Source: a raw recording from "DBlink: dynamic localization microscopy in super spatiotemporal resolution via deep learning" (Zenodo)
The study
The authors present DBlink, a neural network that takes a video of single-molecule localization data and outputs a reconstructed video. They try it on simulated structures, on experimental data with controlled motion, and on live cells.

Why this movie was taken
It is one of the live-cell tests, showing part of a living human U2OS cell transiently expressing COX8A-HaloTag7, which marks mitochondria. The label is 1 nM of an exchangeable JF635 HaloTag ligand, imaged by PAINT (647 nm, inclined illumination). White on black is mitochondrial signal as drawn by the network, not raw camera data. The network was trained on simulations and interpolates in space and time, so brightness is not concentration, and brief gaps, flicker or fine links may be artefacts. Single panel, 337 frames about 2.13 s apart, from about 1 s to 11 min 58 s; the clock is cropped off. Pixel size is uncertain (about 0.026 µm by this video's scale bar, but the authors' other videos of the field disagree). No treatment or stimulus is reported. Black rectangles cover text labels; the top-left one hides a little of the specimen.

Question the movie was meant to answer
What do the shapes, positions and connections of mitochondria do over about 12 min, as far as this reconstruction can show?

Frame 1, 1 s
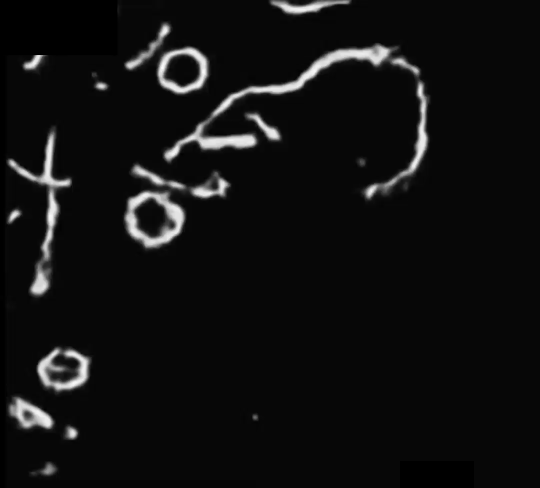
Mitochondria in this part of a U2OS cell form a sparse set of separate tubules, rings and short pieces rather than one continuous network. COX8A is an inner-membrane subunit of complex IV, and the ligand's developers describe this fusion as marking either the inner membrane or the matrix (PMC9912333), so the tag follows the mitochondrial interior; the exchanging ligand keeps replenishing the localizations. In mammalian cells generally, motors move mitochondria along microtubules, DRP1 divides them, mitofusins and OPA1 fuse them, and contacts with the ER and actin help set where they divide. None of that machinery is labelled, so the movie can test only its outcome: whether mitochondria move, bend, join or separate over 12 minutes.

At the start, one long mitochondrion, or two lying end to end, arches around an unlabelled area, with a thin break where its thick part meets a slender curved part. A short, forked rod abuts its other end, and farther off two tubules cross; either could be a junction or mere overlap. Three closed rings, roughly 1.2 to 1.5 µm wide if the scale holds, could be doughnut mitochondria or, if the label lies at the inner membrane, swollen ones labelled at their rim. Other work links such shapes to stress, but one frame cannot establish that here. The empty expanse is probably a region poor in mitochondria, or lies beyond the cell edge.

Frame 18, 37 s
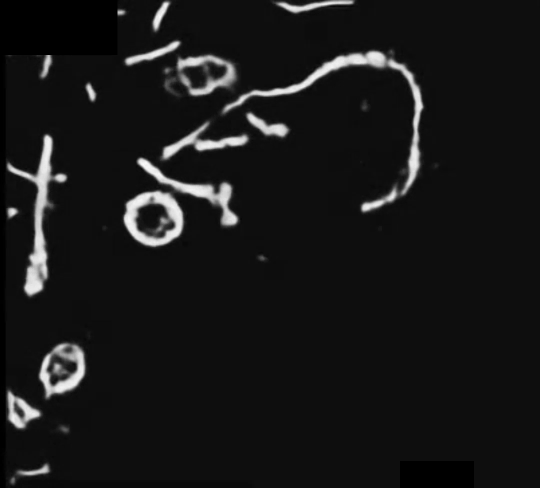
The mitochondria mostly hold their places while bending and remodelling locally, as organelles tethered to the cytoskeleton might. In the long arched mitochondrion, the break at the bend persists to 18 s and is bridged by 24 s, while the stretch near its other end thins progressively and is interrupted by 37 s. Fusion at one site and constriction toward division at the other would fit, but so would changing label sampling; lasting connection or separated motion must decide.

The tubule above the large ring gains a hooked end: a detached patch appears beside it by 14 s and is linked by 31 s, through extension, fusion or delayed labelling. The upper ring stays round until 24 s, then abruptly shifts roughly 0.5 µm (if the scale holds) toward the arch and distorts; its doubled outline probably blends old and new positions. Signal inside the two lower rings slightly favours swollen bodies over doughnuts, whose holes would be cytosol, although overlapping membrane or reconstruction error remains possible.

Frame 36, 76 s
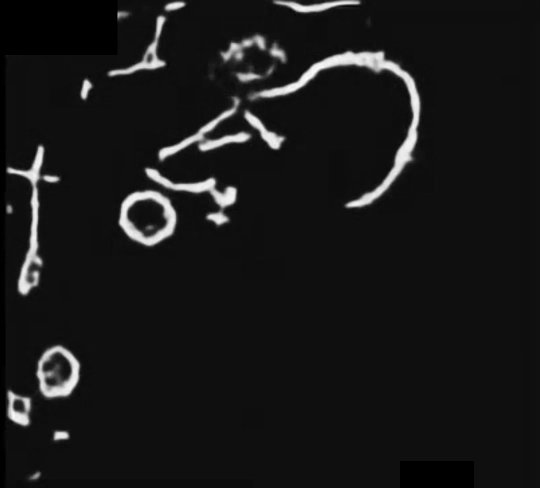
The mitochondria keep remodelling locally, and some earlier changes now have better support. In the long arched mitochondrion, the connection at the bend holds throughout and its width evens out, consistent with one continuous organelle. At its other end, a faint beaded link to the rod returns by 50 s, then opens again closer to the arch, while the rod grows toward it. The break at 37 s therefore was probably not a completed division; this one may be.

Near the cell's upper tubules, one reaches a neighbouring rod between about 50 and 59 s and stays joined, with a small loop at the junction. This could be fusion or close apposition.

The upper ring resolves to one outline by 44 s, supporting blended positions earlier. It then moves about 1 µm (if the scale holds) past the arch's rod-side end, brushing it from about 54 to 67 s just as that link opens, so the passing ring may have helped part them. It ends fragmentary, probably because it outpaces label sampling. The large ring's interior largely clears, weakening my earlier preference for a swollen body; its brief link to the tubule above is gone by 76 s.

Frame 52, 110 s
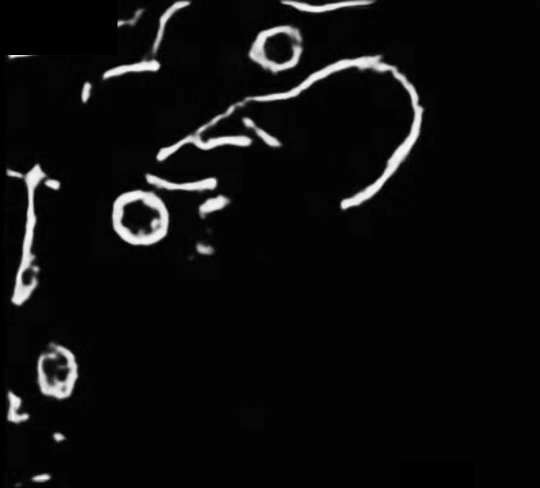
The mitochondria exchange connections without a clear net gain or loss. The long arched mitochondrion and the rod narrow their gap from 93 s and are joined by a thin, beaded thread at 110 s, so the separation I flagged as a possible division now looks reversible. Refusion would fit, but so would a tether too thin to be sampled reliably. The short tubule beside the rod becomes a smooth side branch by 93 s, suggesting fusion, though overlap is not excluded.

The hooked tubule above the large ring loses its neighbouring patch between 86 and 93 s. The gap persists, favouring separation, while a smaller fragment beyond appears to drift roughly 0.8 µm (if the scale holds) farther off, perhaps by transport.

The upper ring is whole again by 82 s, so its fragmentation probably was undersampling. It holds until 93 s, then jumps roughly 0.6 µm along the arch, leaving a faint trace at 99 s. Such pauses and jumps suggest intermittent pulling or release of a tethered organelle.

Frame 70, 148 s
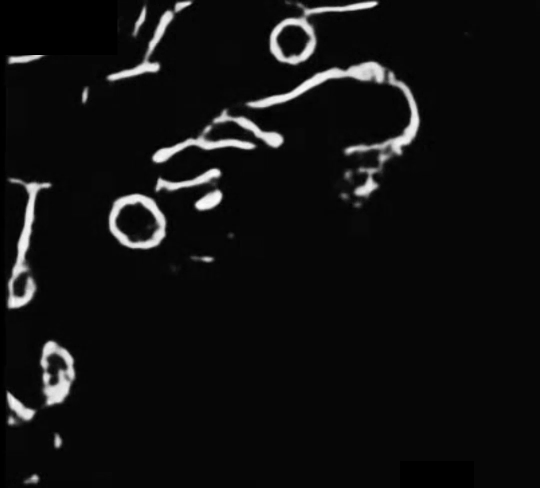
The long arched mitochondrion loses its link to the rod, which now joins another partner. The thread holds until 129 s, parts at the arch by 135 s, and by 142 s runs into the short oblique tubule beside it. The arch keeps a blunt end, so the thread probably belongs to the rod. Division followed by fusion would fit, but so would a thin extension switching contacts, since no exchange of contents is tested.

The arch's free end stays put until about 138 s, then becomes unsettled. A separate patch appears about 1.5 µm (if the scale holds) inside the curve at 140 s and is joined to the shaft by 148 s, while the old tail breaks into pieces without vanishing. The tail may be swinging inward through pulling or tether release, leaving a trace, or another small mitochondrion may be touching it; the frames do not yet decide. The bend also broadens and turns ragged, through swelling or blended motion.

The upper ring drifts to touch the tubule above. The large ring's interior clears further, favouring a doughnut or rim-labelled body.

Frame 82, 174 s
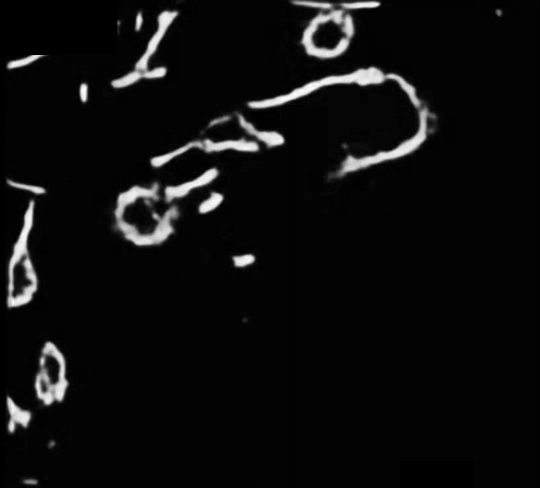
The mitochondria mostly move within local limits, and their motion comes in bursts. The long arched mitochondrion's tail does not keep the inward position it seemed to take: the inward arm dissolves while the tail re-forms from 157 s close to its old line, its tip only about 0.7 µm (if the scale holds) from where it had been. The arm was therefore a brief excursion, another small mitochondrion or a reconstruction error. From about 165 s the tail does drift inward, more gradually. Its bend stays thick but loses its ragged side and meets the slender curve at a narrow neck. The neck still holds, so it shows no completed division.

The upper ring shows two overlapping outlines at 161 s, then settles about 0.8 µm farther along the tubule above, still touching it. A small fragment below the large ring similarly jumps about 1 µm near 157 s, then stops. Intermittent motor pulling or release from a tether would fit both.

Near the cell's lower tubules, a T-shaped contact thins from 161 s and is open by 174 s, while the tubule's looped end lengthens; division or loss of mere contact could explain this. The large ring turns ragged as it shifts toward the neighbouring tubule, so rupture cannot be inferred.

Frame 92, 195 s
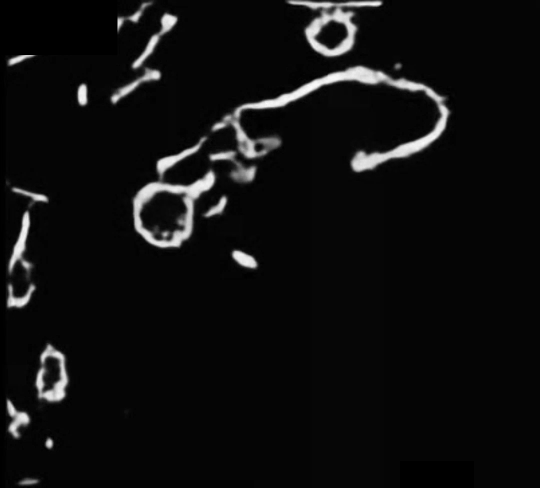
The large ring joins the neighbouring tubule, so far the movie's best candidate for fusion. As the ring shifts roughly 0.6 µm (if the scale holds) toward it, the tubule's end sits at the ring's ragged side, and by 185 s the rim closes smoothly onto it. The ring's hole is then about 60% larger in area than at 167 s, as if the tubule's membrane had been added to the rim. Close apposition with flattening remains possible, but the ragged gap was no lasting rupture.

The long arched mitochondrion regains contact with the oblique tubule between 185 and 191 s. The rod, meanwhile, parts from its side branch by 185 s, so the fusion I suggested there was either reversed by division or never more than contact. The branch instead meets the oblique tubule's swollen end, and the joined end then breaks up as faint patches about 1 µm apart, probably because it is moving. The arch's slender curve frays, then smooths about 0.5 µm farther out with its neck still connected, so this part bent without dividing.

Near the upper tubules, the junction held since about 50 s opens at 195 s, too recently to call division.

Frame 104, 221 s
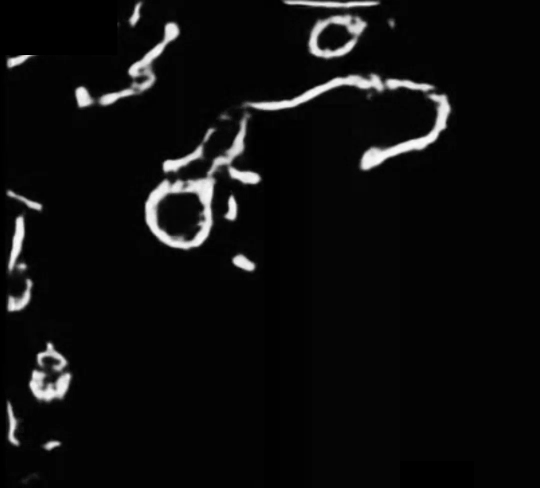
The large ring takes in more of its neighbouring tubule: the tubule stands out less and less, reduced by 221 s to a thick corner of the rim, while the ring's hole widens further. This strengthens the case for fusion, although a tubule tilting or sliding along the rim could look similar. The ring moves a further 0.4 µm or so (if the scale holds) and briefly bridges to a small curved fragment, then loses it.

The long arched mitochondrion has exchanged partners: by 208 s the oblique tubule runs as a near-continuous chain from the arch's end to the large ring, while the rod's thread breaks up near the arch by 221 s. End-to-end fusion plus division would explain this, but so would sliding contacts; the link at the arch is now very thin. The joined end of the side branch and oblique tubule did move: its upper patch fades by 204 s as the lower becomes a compact rod about 1 µm away.

The upper tubules rejoin by 208 s, so their opening at 195 s was no lasting division. The lower ring narrows at its waist from 208 s into a small loop above an open cup, possibly constriction, folding or motion. New breaks in the arch's bend coincide with its inward shift, so blended motion is likelier than division.

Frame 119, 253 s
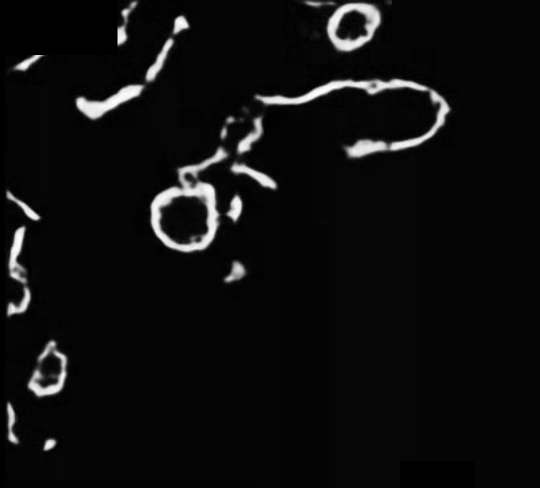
The large ring finishes taking in its neighbouring tubule, which by 229 s is only a thick corner of a rim now about 1.8 µm across (if the scale holds), with its hole nearly twice its area at 167 s. No separate tubule remains, so fusion is the likeliest reading. The long arched mitochondrion meanwhile loses its short-lived connection to the ring: the oblique tubule's lower end parts from it by about 229 s and its upper end stands clear of the arch by 236 s, so that exchange was either undone by division or never more than contact. The ring instead gains the rod: faint bridges become a stalk at 242 s and a small loop by 249 s, as fusion or close apposition might produce. A thread also reaches the curved fragment beside it around 246 s and thins again by 251 s.

The lower ring reopens its waist and is nearly one outline by 253 s, so the narrowing was not a completed division. The arch's bend seals by about 231 s, supporting blended motion, while its free end extends by about 0.5 µm. The upper tubules' loop unfolds, but their junction stays narrow. Another burst moves the upper ring about 0.7 µm between 242 and 249 s, leaving a trace that fades as its outline resolves.

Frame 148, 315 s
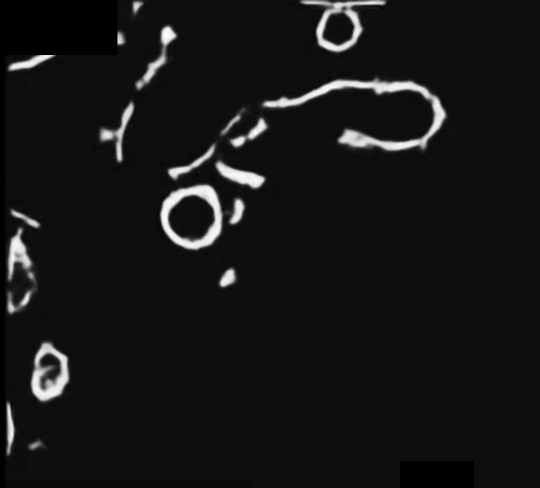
The upper tubules separate at their long-narrow junction, a candidate for mitochondrial division. The junction is still bridged at 283 s, opens by 291 to 293 s and widens to roughly 0.3 µm by 315 s (if the scale holds). Meanwhile the lower tubule thins and its end shifts by up to 1.7 µm, so pulling may have helped part them; detachment of tubules that never shared membrane would look similar. Its swollen, forked end at 274 to 283 s probably blends old and new positions, but the remaining side arm could be a real branch.

The large ring loses the rod: their looped stalk shrinks by 263 s and a clear gap persists from 293 s, so any fusion was reversed or they only touched. The ring stays closed and smooths, with no sign of giving back the tubule it took in, and contracts slightly. The rod's thread nearly reaches the arch again around 274 to 283 s, then thins, another unstable contact. The upper ring narrows slightly, drifts under 1 µm and stays in contact with the tubule above through a short neck.

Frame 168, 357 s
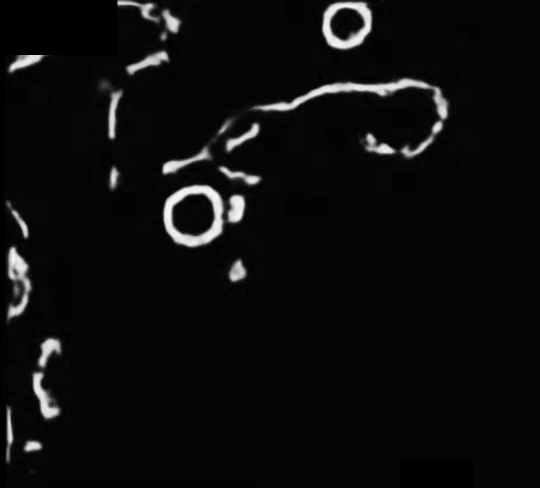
The lower ring opens, the clearest change of shape here. It constricts at its waist by 336 s, loses much of one side by 342 s and is a broken C by 357 s. A ring-shaped mitochondrion severed at one point could uncurl this way, but the earlier waist reopened, so folding, tilting or motion faster than sampling remains possible.

The upper tubules stay apart, which supports separation without proving division. The upper one also parts from its bulbous end by 330 s. The lower one loses its side arm, probably a lingering trace rather than the branch I suggested, and a separate fragment appears beyond its tip and lengthens from 342 s.

The rod's thread again nearly bridges to the arch by 357 s. The arch's free end curls inward by roughly 0.6 µm (if the scale holds) and turns beaded, as in earlier bursts of motion, so I would not call this fragmentation. The large ring stays closed, with the curved fragment now touching its side.

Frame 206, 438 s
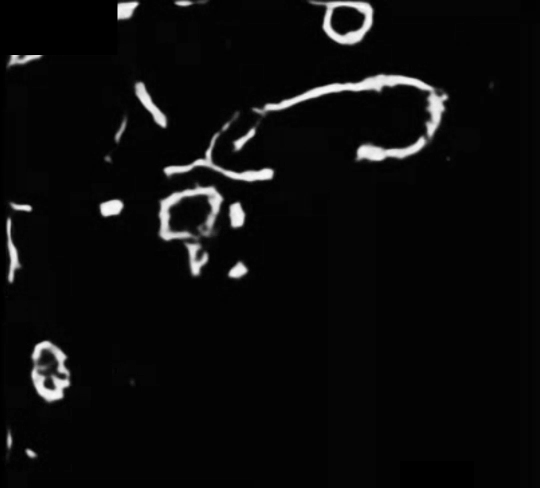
The large ring, closed and round through 411 s, bulges at its lower rim by 426 s, then turns angular with a forked projection about 0.9 µm long (if the scale holds) by 438 s. Motors pulling a tubule from the membrane could do this, as the kinesin KIF5B does to mitochondria in other work (PMC7478960), but another mitochondrion arriving or blended motion of the ring is possible.

The rod gains a partner: the small tubule below its thread, probably its own former side branch, closes in, touches by about 398 s and forms a smooth three-way junction by 426 s. Fusion is plausible. Its thread to the arch becomes continuous, then frays at 438 s.

The lower ring narrows to a near-straight bar by 385 s, then broadens back into a closed oval with a crossbar by 438 s. A ring tilting edge-on now fits better than my severed, uncurling one.

The upper tubules touch again around 385 and 411 s before the upper swings away, weakening the case for division. The arch's tail is continuous again, so it never fragmented.

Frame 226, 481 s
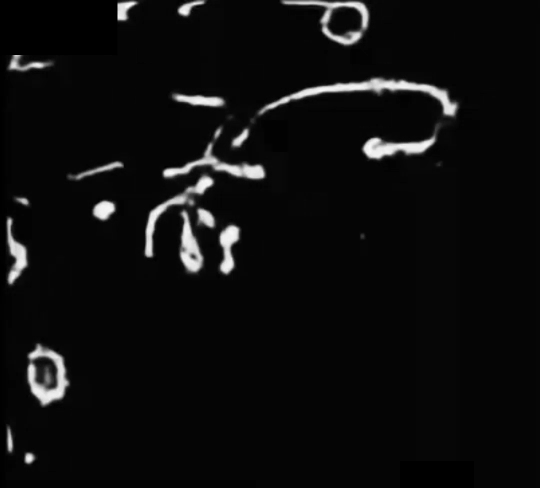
The large ring opens and then comes apart, now the movie's strongest candidate for mitochondrial division. Its lower rim frays at 445 s and is gone by 453 s, leaving an arch whose inner side still runs down into the projection. That side then breaks from 460 s, and by 481 s a curved tubule, short pieces and a drop-shaped body with a small hole lie apart or barely linked. Pulling on the projection, followed by division, could do this. The opening has lasted about 30 s, but the lower ring recovered from a similar opening, so tilting or folding remains possible.

The two small mitochondria beside it meet as a dumbbell by 481 s, through contact or early fusion. The thick upper tubule jumps about 1 µm (if the scale holds) between 445 and 453 s, then holds, another burst of motion.

The long arch's neck thins to faint beads from about 477 s as its bend moves outward, too recently to call division. The lower ring's crossbar dissolves into a faint central streak, so it was probably no stable partition.

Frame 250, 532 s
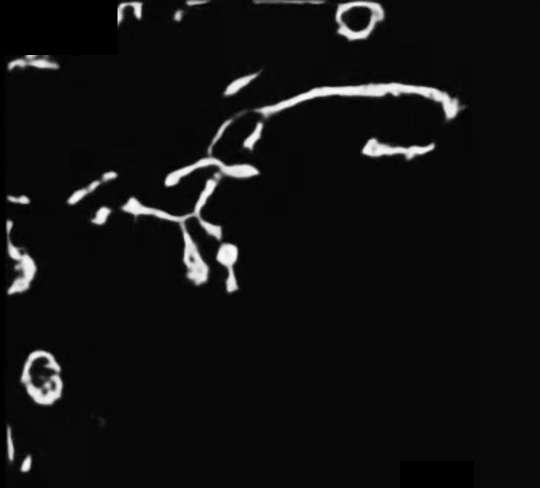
The large ring has opened into a branched mitochondrion rather than dividing. The pieces I took as my strongest case for division at 481 s are joined by 490 to 494 s, though the short side piece links only intermittently until about 524 s. Their separation was therefore brief, or a sampling error. The former rim swings outward by roughly 1.5 µm (if the scale holds), with a doubled tip at 524 s, and lies nearly straight by 532 s. This unfolding makes an edge-on ring unlikely and suggests that the loop opened at one point and the arm was pulled outward, perhaps by a motor.

The long arched mitochondrion loses its neck: only faint beads remain at 490 s, they are gone by about 500 s, and the gap stays open through 532 s with its tail almost stationary. Division is plausible, but a neck too thin to sample remains possible, especially since an early break at this bend closed. At the arch's other end, the rod's thread fills in and reaches it by 532 s; fusion or contact would look alike. The dumbbell parts and rejoins, so that link remains uncertain.

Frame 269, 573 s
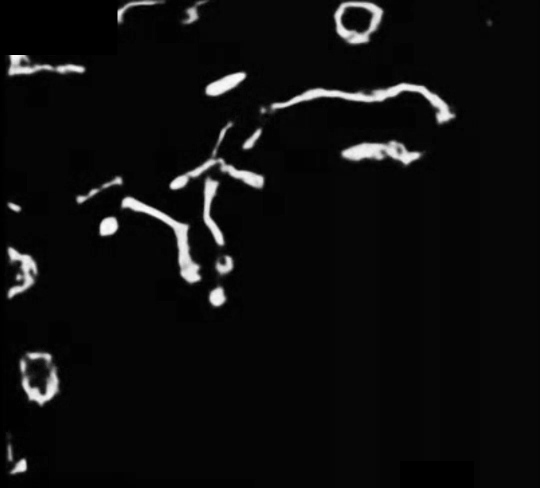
The opened large ring now splits in two, a promising candidate for mitochondrial division. The thin bridge between its two forks holds through 560 s, is broken by 566 s and is a clear gap at 573 s, leaving two smooth, bent tubules. Division at this narrow site fits, but the gap is recent, and apparent breaks here have closed before. If the halves were only touching, they simply came apart. The upper half also loses its faint contact with the rod.

Division of the long arch gains support: its tail shifts roughly 0.4 µm (if the scale holds) farther from the break from 566 s, while the bend it left barely moves, so the two now move independently. At the arch's other end, the rod's thread breaks by 552 s as the oblique tubule joins, then that parts too, so both links look like transient contacts.

The dumbbell separates by 552 s; its lower body rounds up while the upper appears hollow, through rim labelling or sparse sampling.

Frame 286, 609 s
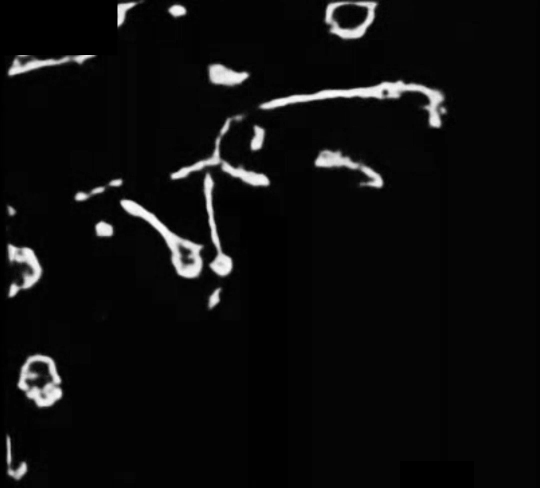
The former large ring's two halves now behave as separate mitochondria, which strengthens the case for division. The gap between them stays open for the whole interval, although one half's loop has drawn close to its sister again by 609 s. The upper half straightens, thins and gains a new partner: the dumbbell's upper body touches its tip by about 586 s and forms a smooth terminal bulb by 596 s, as the lower body loses contact. Fusion with the bulb fits, but tight apposition would look the same. The lower half's bent arm broadens from 579 s into a looped end, perhaps by curling back on itself or by swelling with a labelled rim; its interior is not fully clear.

The long arch's detached tail makes another burst, doubling and smearing at 586 to 596 s before settling, hooked, about 0.8 µm (if the scale holds) farther from its old attachment. Its gap has now lasted over 100 s, making division likelier. The oblique tubule bridges to the arch until 596 s, then parts, another transient contact.

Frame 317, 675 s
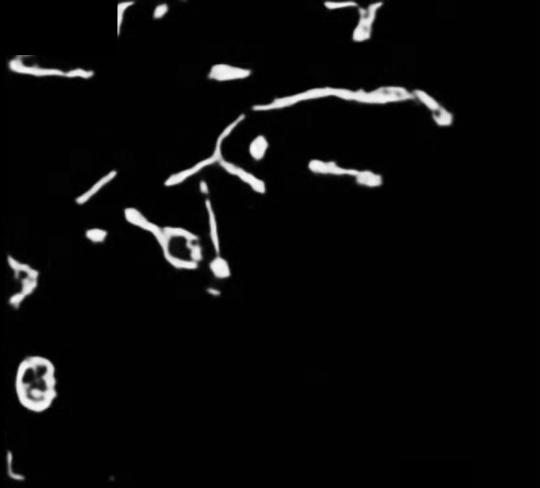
The lower half of the former large ring enlarges its looped end while its straight stem shortens by roughly 0.5 µm (if the scale holds), mostly after 641 s. Stem membrane may be feeding the loop as it curls or is pulled sideways. The hole clears and nearly triples in area, favouring curling over the swelling I suggested, although the rim is still ragged. The halves remain apart, further supporting division. The upper half keeps its bulb but breaks near its other tip from 665 s, through division or undersampling of a very thin tubule.

The long arch's tail loses its hook and straightens, its waist thinning briefly near 626 to 639 s; it is still separate after about 175 s, so division there is increasingly credible. The arch's other end holds the rod's thread from 620 to about 654 s, then loses it again; the rod's three-way junction frays at 631 s but re-forms smoothly, fitting fusion.

The lower ring reseals by 654 s with internal strands, weakening any case for lasting rupture. The upper ring, partly outside the field, becomes Y-shaped between 641 and 654 s, by opening, folding or tilting.

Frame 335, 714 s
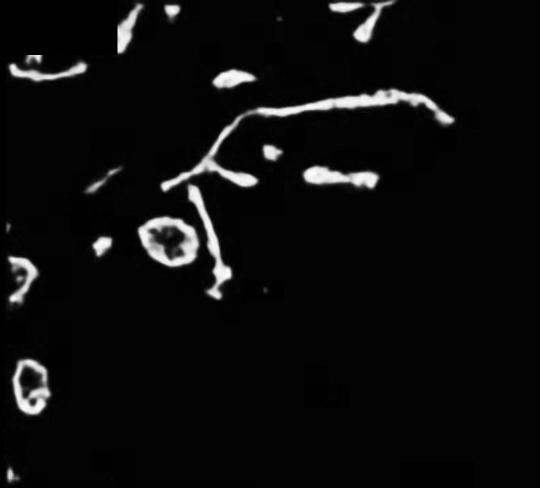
The lower half of the former large ring has become a closed ring again, without rejoining its sister. Its ragged side closes by about 688 s, the stem persists to 695 s, and the rim then widens and absorbs the stem by 714 s. That order supports stem membrane feeding the loop, although flattening or rim-labelled swelling could contribute, since the interior stays frayed. The halves have now stayed apart for about 140 s apart from faint contacts near 701 to 707 s, which still favours division.

The upper half's tip break seals by 695 s, so it was undersampling rather than division. Its bulb re-joins the dumbbell's lower body by 714 s, an unstable partner so far.

The rod's thread reaches the arch again by 714 s; after so many reversals, this could be contact or fusion. A brief spur at 695 to 701 s probably blends its old and new positions. The arch's detached tail remains separate after about 200 s, the movie's most durable apparent division.

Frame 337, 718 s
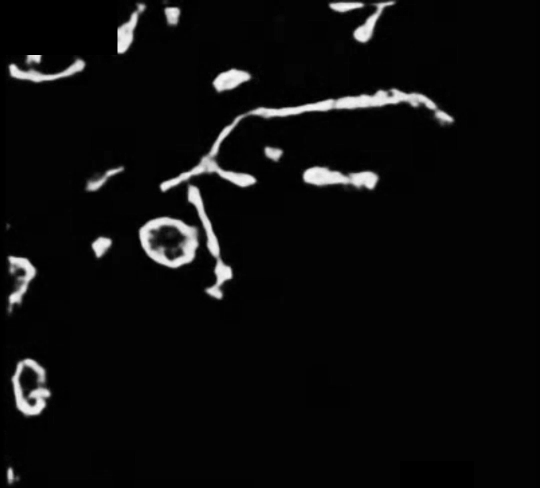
The mitochondria make no clear new move in these last 4 s, too short a span to tell most remodelling from flicker. The rod's thread still reaches the long arch, and the bulb still touches the dumbbell's lower body; neither contact has lasted long enough to favour fusion. The lower ring's side thins to a small gap and the arch's outer tip narrows, but similar openings have closed before, so I would not call either rupture or division.

Over the whole movie, these mitochondria mostly stay local, move in bursts and repeatedly exchange contacts. Two separations outlast that turnover: the arch's tail from its bend, for over 200 s, and the former large ring's halves, for about 145 s apart from faint contacts. Division is the likeliest reading of both. Fusion has two good candidates: the large ring's uptake of its neighbouring tubule from about 185 s, after which no separate tubule was seen, and the rod's three-way junction, intact here despite brief fraying. Without a marker for the division or fusion machinery, or a test of content mixing, none is proven.

